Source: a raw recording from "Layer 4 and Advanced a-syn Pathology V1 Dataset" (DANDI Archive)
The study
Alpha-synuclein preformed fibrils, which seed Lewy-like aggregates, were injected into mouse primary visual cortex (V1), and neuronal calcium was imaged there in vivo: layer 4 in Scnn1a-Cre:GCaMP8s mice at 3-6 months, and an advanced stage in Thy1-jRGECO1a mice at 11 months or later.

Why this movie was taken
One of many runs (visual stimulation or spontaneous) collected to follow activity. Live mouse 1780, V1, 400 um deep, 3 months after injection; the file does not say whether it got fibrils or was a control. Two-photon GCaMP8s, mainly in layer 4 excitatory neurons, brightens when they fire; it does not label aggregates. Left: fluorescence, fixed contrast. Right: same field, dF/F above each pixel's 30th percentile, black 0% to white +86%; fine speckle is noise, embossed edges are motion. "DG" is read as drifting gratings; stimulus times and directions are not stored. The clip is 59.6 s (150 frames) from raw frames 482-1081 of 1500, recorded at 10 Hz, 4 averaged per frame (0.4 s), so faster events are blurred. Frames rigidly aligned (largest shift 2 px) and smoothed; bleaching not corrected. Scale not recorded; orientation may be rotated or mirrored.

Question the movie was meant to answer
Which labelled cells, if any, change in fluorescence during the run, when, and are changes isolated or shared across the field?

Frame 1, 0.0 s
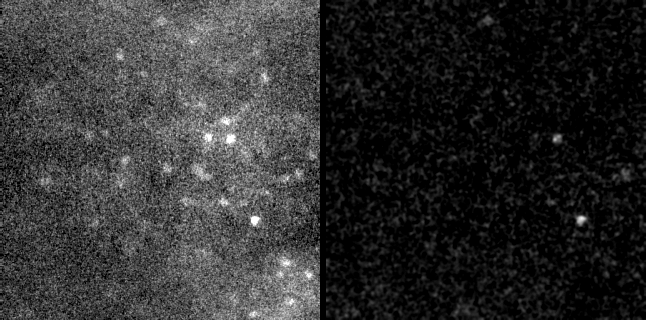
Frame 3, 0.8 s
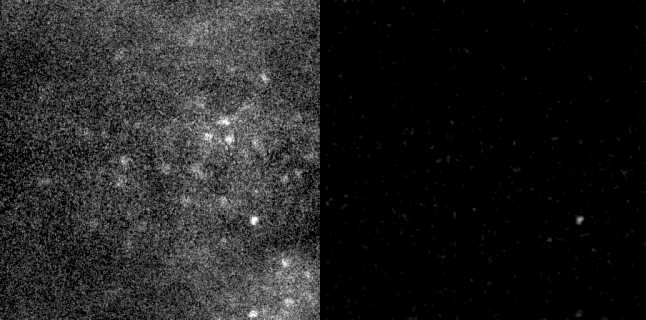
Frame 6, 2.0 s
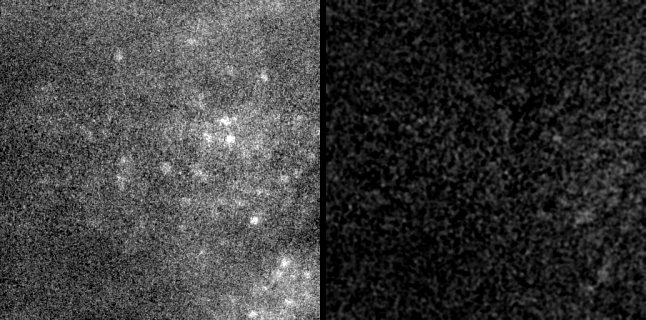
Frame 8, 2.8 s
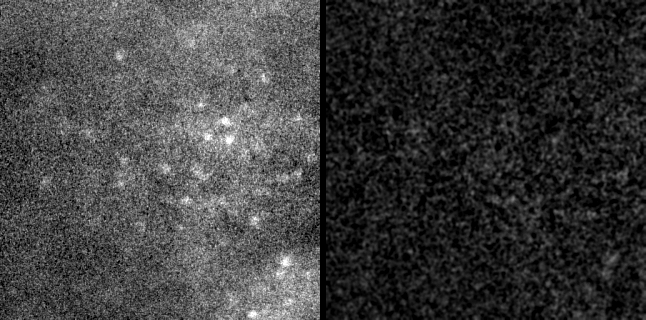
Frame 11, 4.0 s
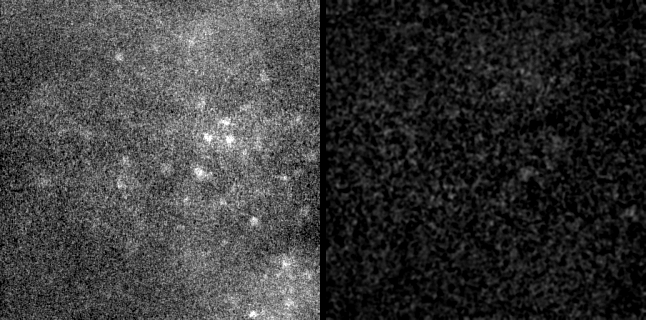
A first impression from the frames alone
The 4 s shared rhythm has troughs of unequal depth, with near-skipped troughs at about 8, 28 and 40 s. Seen: the kymograph shows dark gaps on a roughly 4 s schedule, but the haze stays up through about 8, 28 and 40 s. Inference: stray light from a fixed screen cycle should give troughs of similar depth. Uneven depth therefore points to a biological source, such as neuropil whose decay depends on the preceding or following grating, or on arousal. Blank or repeated trials could do the same. The rhythm itself is in the notes; the variation between cycles is the unexplained part.

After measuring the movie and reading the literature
Background glow sometimes stays up between regular dips
In a run labelled as visual stimulation, the diffuse calcium glow of mouse visual cortex dips about every 4 seconds, but 2 of 14 measured dips nearly vanish and a third is halved, which chance overlap with ongoing field-wide fluctuations could explain, although their cause was not recorded.

Not testable first: no stimulus log, pupil, running record or calcium-insensitive channel is stored, so the cause of any single skipped dip is inferred.

Seen: the diffuse glow rises and falls every 4.02 s, and a 4.0 s fold explains 58% of its variance. It is taken to be neuropil and out-of-focus GCaMP8s. Dip depth ranges from 2% to 22% of fluorescence above dark. Of 14 measurable dips, two nearly vanish (8.8 and 40.8 s) and one is about halved (28.8 s), as the first reader said. Left and right halves of the field agree (r=0.99), and lateral motion is no larger at these times. The dips deepen and vanish over the whole field.

The first reader took unequal depth as evidence against stray screen light. That step is weak, since screen content can vary. Brightness is a better test: added light should change bright and dim tissue equally, but the rhythm and the filling of the shallow dips both scale with local fluorescence. Display clipping could have imitated this. It did not: the result holds in little-clipped blocks and with medians, with 15-16% filling throughout. A small additive part remains possible, as some component intercepts reach 0.2-0.3.

All 4 other DG movies have the rhythm and some near-absent dips; the same mouse's spontaneous run has no 4 s rhythm but fluctuates field-wide by a similar amount. Adding those fluctuations to each movie's average cycle gives skip counts compatible with 5 of 5 DG movies. In this movie two are observed where 0.56 is typical (P=0.19), and depth variability is at the model's edge (P=0.09). Thus chance coincidence of an evoked rhythm with ongoing activity is sufficient, though not proven. Mouse visual cortex is known to add ongoing fluctuations as large as its visual responses (PMC6510533) and to share neuropil fluctuations across the field during gratings (PMC5519560).

Two results do not fit simple addition. Variance is about four times larger in dips than on plateaus in this and one other movie, though not significantly in the other three. And soma patterns after the three shallow dips are slightly alike (top 1% of triples, chosen after the fact), which keeps grating tuning open, although no repeating sequence is apparent.

The clip covers 600 of 1500 raw frames. Nothing here can be linked to synuclein, since injection status is unrecorded. The finding is real but, on this evidence, ordinary.

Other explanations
1. Trough depth set by the preceding or following grating: about 20%. Untestable without the log. For: soma patterns in plateaus after the three shallow troughs are alike (pair r 0.06, 0.20, 0.31; top 1% of triples), and two of them are eight cycles apart. Against: post hoc; patterns before them are not alike (-0.06, 0.17, -0.02); trough level is unrelated to the preceding plateau (0.09) though related to the following one (0.55), which tuning or a slow fluctuation could both give; lags 5, 7 and 8 of depth correlate 0.44, 0.33 and 0.27, so no lag stands out.
2. Omitted or blank trials: about 5%. Fits only if the trough, not the plateau, is the evoked event; which is which is not known. The continuum of depths argues against all-or-none omission.
3. Stray screen light as main cause: about 4%. Uniform added light would change bright and dim tissue equally; it does not.
4. Laser power or detector gain: about 4%. Also proportional. Against: spatial pattern reproducible beyond brightness (split-half r 0.51), and the 4 s lock is in 5 of 5 DG movies and not in the spontaneous one. The spontaneous fluctuations themselves could still be partly instrumental: they have no independent control.
5. Motion or focus: about 2%. Lateral shift excluded; axial shift not measured.

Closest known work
Nearest: PMC6510533 (opened by passages): widefield calcium and voltage imaging in mouse visual areas; ongoing fluctuations, often as large as the visual response, add to it and explain much trial-to-trial variance. Same idea; differs in being widefield and using bilateral symmetry.
PMC5519560 (opened by passages): two-photon neuropil during drifting gratings, mouse V1 layer 2/3; stimulus-driven, with field-wide shared fluctuations (patch noise correlation about 0.67 awake). Also reports neuropil responses as more reliable than somata, which does not favour large variability, though its measure is of responses, not gaps.
PMC6527544, PMC6858466 (abstracts only): stimulus onset reduces trial-to-trial variability in macaque cortex and human MEG. PMC5883328 (abstract only): arousal modulates mouse V1.
PMC8643497 (opened by passages): synuclein fibrils raise activity and synchrony in somatosensory cortex; no bearing here without injection status.
Left as new: only the per-gap description in a Scnn1a-Cre GCaMP8s field.

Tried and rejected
Fixed repeating sequence: no lag stands out. Dependence on preceding plateau: r=0.09. Lateral motion: none. Clipping as the source of the brightness dependence: rejected, the result survives low-clip blocks and medians. Darkest pixels as unlabelled tissue: they modulate by the same fraction, so they are not a GCaMP-free control. First motion run failed on a software argument and was repeated.

